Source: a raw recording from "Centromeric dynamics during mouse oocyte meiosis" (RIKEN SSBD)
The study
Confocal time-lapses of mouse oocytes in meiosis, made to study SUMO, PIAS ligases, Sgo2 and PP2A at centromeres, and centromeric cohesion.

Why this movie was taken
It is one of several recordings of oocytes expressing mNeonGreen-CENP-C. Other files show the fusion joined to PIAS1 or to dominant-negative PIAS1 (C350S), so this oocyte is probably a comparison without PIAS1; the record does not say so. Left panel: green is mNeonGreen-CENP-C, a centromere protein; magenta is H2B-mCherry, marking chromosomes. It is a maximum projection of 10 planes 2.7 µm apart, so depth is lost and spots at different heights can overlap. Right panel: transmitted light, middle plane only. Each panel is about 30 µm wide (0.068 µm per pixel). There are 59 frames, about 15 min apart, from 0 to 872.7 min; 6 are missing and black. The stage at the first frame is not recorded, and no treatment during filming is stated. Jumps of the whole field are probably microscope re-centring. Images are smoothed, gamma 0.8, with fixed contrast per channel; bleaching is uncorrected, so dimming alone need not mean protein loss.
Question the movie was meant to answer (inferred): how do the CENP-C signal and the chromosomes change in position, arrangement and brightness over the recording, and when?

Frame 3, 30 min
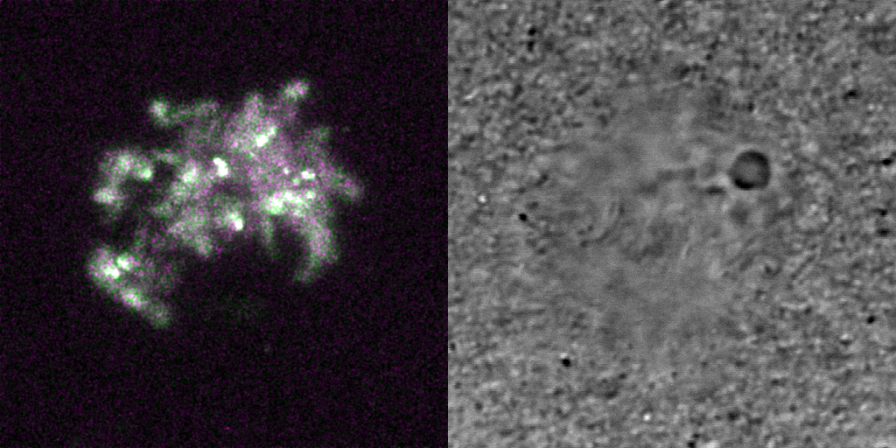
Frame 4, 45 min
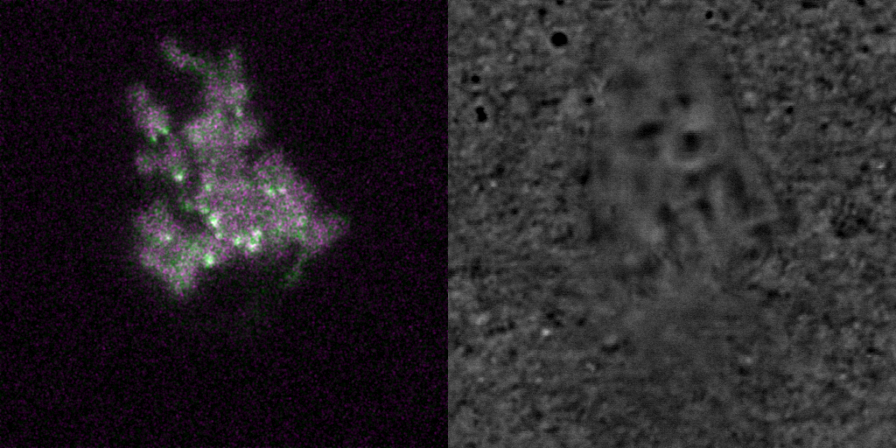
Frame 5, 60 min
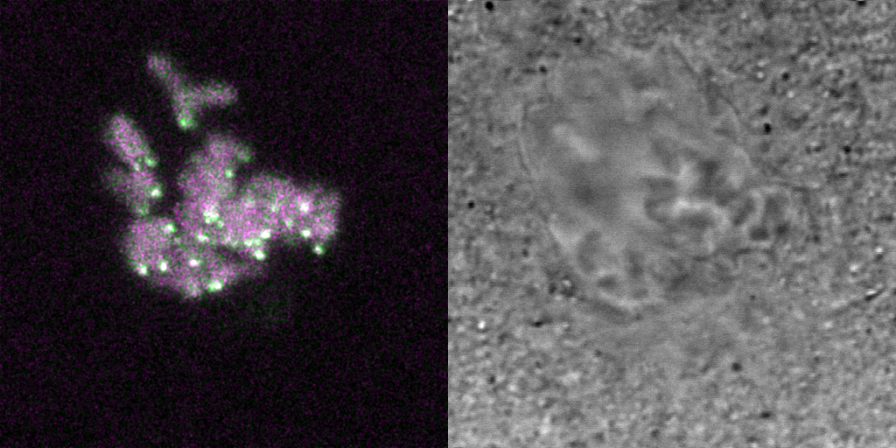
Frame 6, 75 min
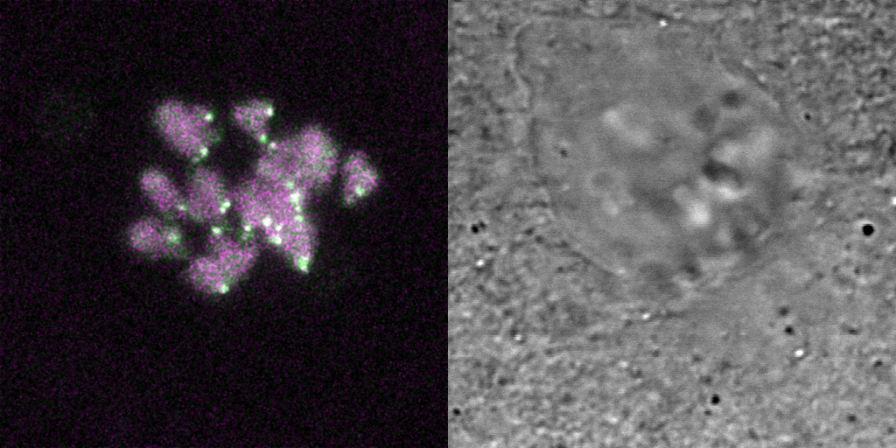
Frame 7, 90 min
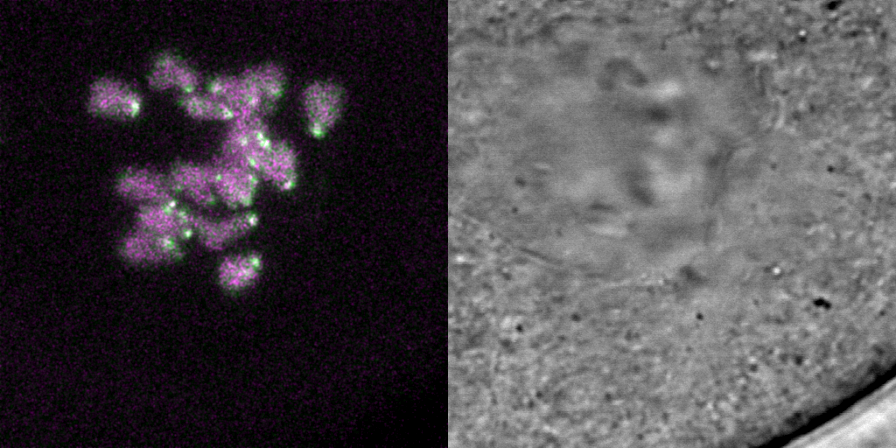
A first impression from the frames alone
CENP-C cycles on and off chromosome arms with the meiotic stage. Seen: mNeonGreen-CENP-C coats the arms just after envelope breakdown (about parity with H2B at 30 min). It drains to about 0.12 of H2B by metaphase I, rises to 0.37 in the first anaphase frame and 0.5 at 632-662 min, then falls to 0.15 by 692 min. Foci stay visible throughout. Bleaching cannot give a rise, and packing or focus should scale both markers. Established: anaphase I follows Cdk1 inactivation; from memory, Cdk1 phosphorylation of CENP-C is reported to favour its binding to CENP-A nucleosomes. Inference: low Cdk1 lets excess CENP-C bind ordinary nucleosomes, and high Cdk1 restricts it to centromeres. The background does not predict this cycle.

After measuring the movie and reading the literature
Tagged CENP-C briefly coats whole chromosomes at anaphase
In the two mouse eggs filmed through the first division, an injected fluorescent centromere protein coated whole chromosomes after the nucleus broke down, slowly left the arms, returned for roughly an hour or less when the chromosomes separated, then left again; why is untested.

The decisive tests are missing: no Cdk1 inhibition, no CENP-C phospho-mutant, no mNeonGreen alone through anaphase, no raw stacks and no native CENP-C. What follows is a behaviour seen in two dividing oocytes, with its cause inferred.

CENP-C should sit where chromosomes carry CENP-A. Here the tagged protein does mark centromeres throughout, but it also binds chromosome arms in a stage-dependent way. In L18, chromosomal CENP-C relative to H2B is 1.05 at 30 min, falls to 0.165 at 602 min, jumps to 0.42 in the first anaphase frame and 0.55-0.57 at 632-662 min, and is 0.20 at 692 min. With foci masked the arms give 0.14, 0.41, 0.51 and 0.17. The set measured at 692 min may not be the one at 662 min, but both sets are at 0.16 by 737 min.

The rise occurs in 2 of 2 oocytes with an anaphase (L21: 0.26 to 0.66) and not in 2 of 2 same-construct oocytes without a visible one, though one of those lacks half its frames; small drifts of up to 0.05 occur there. In L21 the sets separate first and coating follows within 15 min; L18 is too coarse to show this order.

Maximum projection and packing could have produced it, and they do inflate sums: one anaphase set has as much summed H2B as the whole metaphase plate. But in L18's first anaphase frame H2B is no brighter while arm green rises 2.6-fold, and at matched H2B the rise persists in both oocytes. The direction is sound; the fold is approximate.

Inference: excess CENP-C binds general chromatin when Cdk1 falls. Cyclin B1 reaches its minimum about 10 min after anaphase starts, and CDK phosphorylation of chicken CENP-C can favour CENP-A nucleosomes. Against it, germinal-vesicle chromatin, with low Cdk1, is less coated than chromosomes just after breakdown in 4 of 4 movies. RepoMan shows a phosphatase-driven bulk loading at the same moment, so CENP-C may simply report a general switch. Bleaching probably adds to the early drain, since foci dim too in L18, L21 and L24. mNeonGreen-PIAS1(dn) does not coat chromosomes early, which excludes a sticky tag then, not at anaphase.

The source paper was not found, and the record is silent on arms. The nearest opened paper films the same reporter through the same stages and, in the passages read, discusses only kinetochores. What is left as new is the arm cycle itself, for an overexpressed fusion, in two oocytes.

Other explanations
1. A general phosphatase/chromatin switch at anaphase with CENP-C a passive reporter. For: RepoMan loads in bulk on anaphase chromosomes when Cdk1 falls (PMC4703885); same timing. Against: nothing measured here separates it from direct control of CENP-C. Probability as proximate cause 0.5; overlaps the best explanation.
2. mNeonGreen or any injected protein sticking to anaphase chromatin. For: no mNeonGreen-alone movie; the PIAS1(dn) oocyte does not visibly divide. Against: mNeonGreen-PIAS1(dn) gives no clear chromosomal enrichment from f4 (ratio -0.14 to 0.07; 1 of 1 movie), a stage when CENP-C fusions coat chromosomes. Excluded for the early phase only. Probability for the anaphase phase 0.1.
3. Packing, focus, projection or display scaling. For: summed H2B is inflated by packing; black level unknown. Against: matched-H2B rises in 2 of 2 oocytes, and unchanged H2B at f42. Probability as sole cause 0.04; contributes to fold size.
4. Bleaching or turnover of the free pool causes much of the early drain. For: smooth drain in all; foci dim in L18, L21 and L24 too. Against: L15 foci nearly stable. Cannot give the rise. Probability as a substantial contributor 0.35.
5. SUMO/PIAS1 activity on chromosomes. For: the data set's topic. Against: PIAS1(dn)-CENP-C also coats early and drains (1 of 1); anaphase untestable there. Probability 0.1.
6. Licensed CENP-A/CENP-C loading at anaphase. Against: arm signal is lost again within 75 min. Probability 0.04.

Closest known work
NEAREST OPENED: PMC13679647 (passages): mNeonGreen-CENP-C mRNA with H2B-mScarlet in mouse oocytes, filmed GVBD to MII, with an mNeonGreen-alone control. Same reporter, same stages; quantifies kinetochore foci. The passages read mention no arm coating (its videos were not seen). Left as new: the arm signal's loss in MI, return at anaphase I and second loss.
PMC7333888 (opened): review; CDK phosphorylation of the chicken CENP-C motif can enhance CENP-A nucleosome binding, citing Watanabe 2019 (PMC6891089, tried, not available). Same proposed switch; not oocytes, not arms.
PMC4703885 (opened): RepoMan is recruited in bulk to anaphase chromosomes on Cdk1 inactivation. Same kind of dynamics; different protein, mitosis.
PMC6168559 (opened): Cdk1 inactivation timing at anaphase I in mouse oocytes; no CENP-C.
PMC10721191 (opened): Drosophila oocytes; ectopic CID recruits CENP-C to non-centromeric chromatin. Cause is CENP-A misplacement; no anaphase cycle.
PMC13021935 (opened): phosphomimetic M18BP1 with a CENP-C-like motif fails to bind CENP-A nucleosomes. Different protein, and opposite sign.
PMC4236741 (search result only): CENP-C mislocalised on chromosomes of cells overexpressing CENP-A.
PMC5472775 (opened) and PMC8013787 (opened): nothing on CENP-C arm signal in the passages read.

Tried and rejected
Packing/brightness artefact: matched-H2B test, rejected as sole cause. H2B-mCherry bleed-through: bright MI plates in L15/L4 stay low, rejected. Saturation: low at the peak. Bleaching as sole cause of the drain: rejected in L15, kept as contributor. Absolute recruitment from summed green: withdrawn, because summed H2B is not conserved either. Loss within 30 min: withdrawn to 75 min, as set identity across f46 is not tracked. Polar-body asymmetry: 1 of 2, not claimed. Sticky tag: excluded only for the early phase. Foci rise at anaphase: depends on packing, not used. Germinal-vesicle ratios include nucleoplasm, indicative only. Free cytoplasmic pool: too near the display floor. Could not run: kinase inhibition, mNeonGreen alone, raw stacks, endogenous stain. All searches and calls used.

